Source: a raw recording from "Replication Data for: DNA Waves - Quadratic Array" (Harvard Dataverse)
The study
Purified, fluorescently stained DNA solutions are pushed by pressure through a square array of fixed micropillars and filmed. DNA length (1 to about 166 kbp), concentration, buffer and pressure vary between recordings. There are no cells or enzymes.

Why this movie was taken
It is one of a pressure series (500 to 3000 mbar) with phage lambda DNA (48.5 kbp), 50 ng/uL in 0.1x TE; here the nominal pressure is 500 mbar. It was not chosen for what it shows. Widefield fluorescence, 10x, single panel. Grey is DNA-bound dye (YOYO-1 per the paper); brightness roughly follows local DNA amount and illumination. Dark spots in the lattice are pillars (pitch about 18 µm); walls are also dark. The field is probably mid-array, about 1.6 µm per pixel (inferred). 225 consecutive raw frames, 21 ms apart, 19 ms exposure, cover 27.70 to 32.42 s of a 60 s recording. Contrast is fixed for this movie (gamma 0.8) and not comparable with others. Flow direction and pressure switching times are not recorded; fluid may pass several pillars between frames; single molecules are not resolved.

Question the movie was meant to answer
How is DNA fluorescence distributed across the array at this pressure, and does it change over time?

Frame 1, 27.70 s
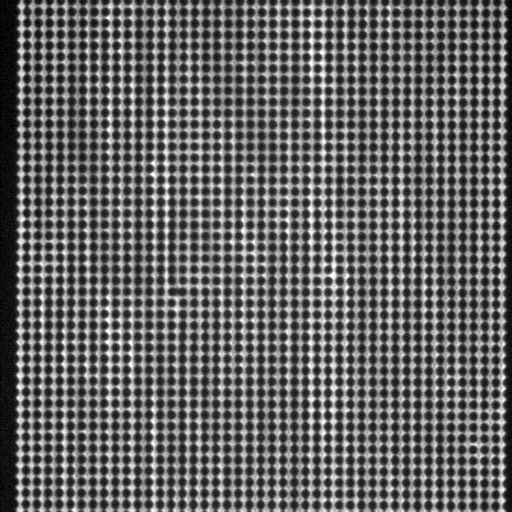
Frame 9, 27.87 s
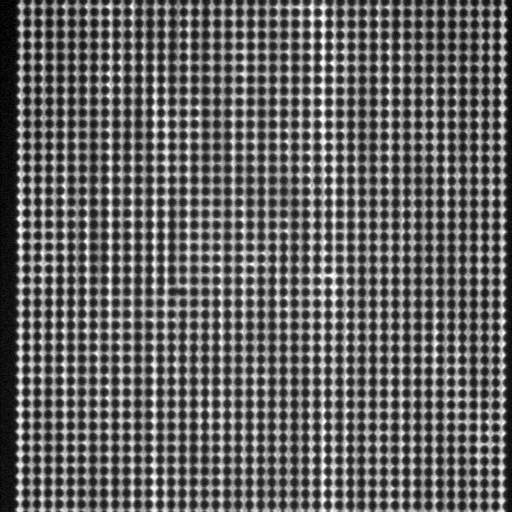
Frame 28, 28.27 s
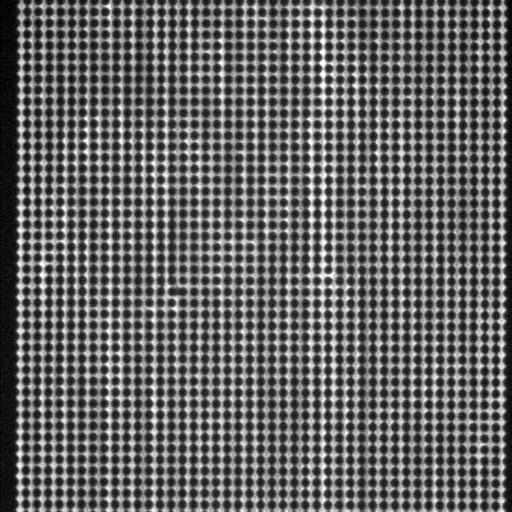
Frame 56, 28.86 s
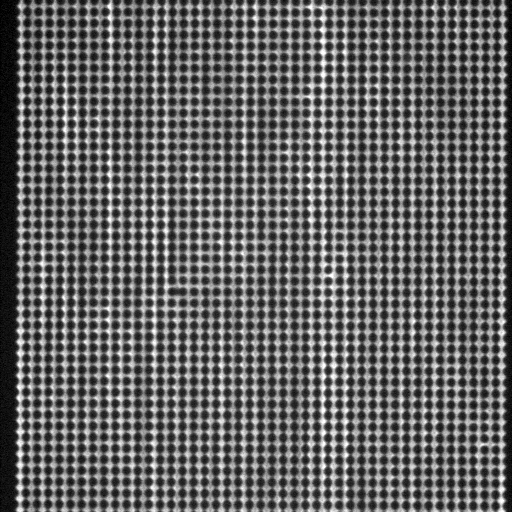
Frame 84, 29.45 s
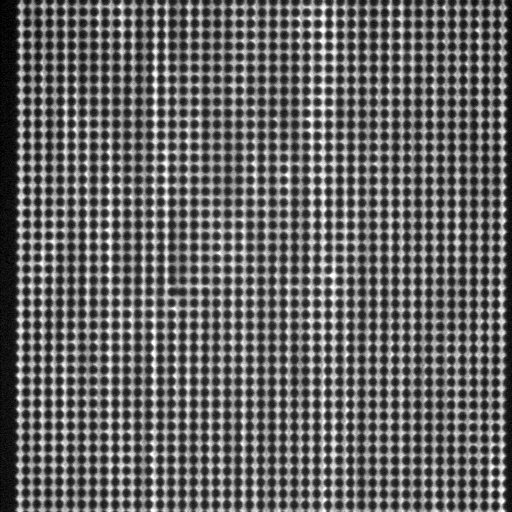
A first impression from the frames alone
Brightness fluctuations grow along the flow without forming waves. Lane fluctuations rise from about 4% upstream to 6% downstream (notes' measurement). Mixing can only reduce the variance of a passively carried solute, so growth suggests that DNA and fluid separate inside the array, or that velocity fluctuations draw on steady lateral contrast (inference). At about 4 mm/s through gaps of several micrometres, shear rates are probably hundreds per second, and lambda DNA relaxes in roughly 0.1 s in water, so elastic effects should be strong (established plus estimate). The field may show a convective instability caught before it saturates into an ordered pattern.

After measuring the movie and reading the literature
DNA flow grows unsteadier in one array field
DNA brightness fluctuates about 40% more downstream than upstream in this field of the pillar array, in most but not all lanes, and the rise was seen in both movies of this partly blocked field but in none of three movies of another field.

The tests that would settle the cause could not be run: the same field before and after blockage, reversed flow, known inlet distance, free dye or short DNA. The nearest test available went against blockage as a sufficient cause: obstructions in the 2000 mbar movie did not raise fluctuations nearby.

The observation stands. The DNA pattern moves up the image at about 4 mm/s, and relative fluctuation between pillars rises from 5.4% to 8.0%. The rise survives noise removal and unit-cell averaging, holds in every third of the movie and has a ratio of 1.435 (1.41-1.47). It is present in 33 of 44 lanes. Focus, illumination and drift do not explain it.

Motion during the exposure does explain part. In lanes 15-25 the pattern slows from about 5.2 to 3.8 rows per frame, so it is blurred less downstream. Matching the blur reduces the rise there from x1.46 to x1.26. Lanes 3-12 and 28-36 do not slow, yet fluctuation grows by half or more.

The rise is not spread evenly. It is flat in the upstream part, then climbs over about 12 rows. The onset seems to slant past a plugged gap, but at 500 mbar a horizontal onset fits almost as well (held-out R2 0.70 versus 0.71). The 3000 mbar movie shows the same field and plug, with growth of 1.72; three movies of another field, at 1000-2000 mbar, show 1.02, 0.95 and 0.94. Growth thus goes with the field in 2 of 2 against 0 of 3 movies, but these are only two places, and pressure is confounded with place.

On mechanism, the claim that growth requires DNA to separate from fluid is not supported in the left lanes. There, steady lane contrast fades as fluctuation rises, and the total is unchanged (11.0 to 10.3e-3). In lanes 15-25 resolved variance rises (5.8 to 8.7e-3), but blur and unresolved fine structure prevent a conclusion. A convective elastic instability remains possible at about 25%. I favour, at about 50%, a local alteration of flow in this field associated with obstruction; its cause and any elastic origin are inferred.

The source paper could not be read. The closest opened paper, from the same group, plots wave strength along the array with about 50 rows of start-up (PMC10893274), so streamwise growth itself is known. What remains is growth in one field and not another, without waves.

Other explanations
1) Generic elastic growth with distance (first reader): about 25%. For: real growth with a horizontal onset fitting almost as well. Against: none in the other field at about 1.7-3.2 times the speed, nearly none in lanes 36-43. This field may lie nearer the inlet; positions are unknown. 2) Exposure smear: a partial artefact, confirmed in lanes 15-25. Matching the smear for the slowdown lowers the downstream rms from 7.76% to 6.74% against 5.33% upstream, so about 40% of the rise there is smear and x1.26 remains. Not the sole cause: in lanes 3-12 and 28-36 speed is unchanged end to end yet rms rises by about 50-60%. 3) DNA-fluid separation as required cause: about 10%. For: total resolved variance over lanes 2-41 rises 30-36% at 500 mbar and 15-30% at 3000. Against: left lanes need none; the mixing argument applies to fully resolved concentration, but smear, sub-lane structure and depth are unresolved. 4) Illumination, focus, offset, noise: <3%. 5) Wandering of steady contrast set by local gradient: correlation -0.14, no simple match.

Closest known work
PMC10893274 (opened, passages), same group: wave strength is plotted against position along the array (Figure 4 by caption), waves need about 50 rows to form, and disordered arrays hold stable and fluctuating regions side by side. Same: streamwise growth of fluctuation in a pillar array. Differs: 400 ug/mL, 2x whole device, ordered waves; here 50 ng/uL, no ordered wave. What is left as new is small: growth in one field of a nominally regular array and not in another, without waves. PMC10603618 (opened, passages): wave onset and microscopic instability with triangular pillars; no defect-related growth in the passages read. Shi & Christopher 2016 (growth of instabilities around cylinder arrays) is cited in a check but not opened.

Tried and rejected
My own first claim of a sharp slanting step was withdrawn: the smoothed per-lane fit gave r=-0.93, but unsmoothed it is -0.70 (lanes 15-37) and -0.45 (lanes 4-24), the profile is a ramp, and a horizontal onset predicts almost as well. Step rows in left lanes wander between thirds. Smear was first estimated as minor; the direct match shows about 40% in lanes 15-25. Rejected as causes: noise, drift, illumination, focus, time drift, local gradient. Lateral-gap brightness as a marker of fluctuation: +0.54/+0.67 in lanes 15-25 but -0.36/-0.46 in lanes 1-12, and it rises downstream in the other field without growth. Variance maps of the other field anticorrelate with this one (-0.25 to -0.66). The 3000 mbar speed is ambiguous (peaks at 4 and 18 rows/frame).

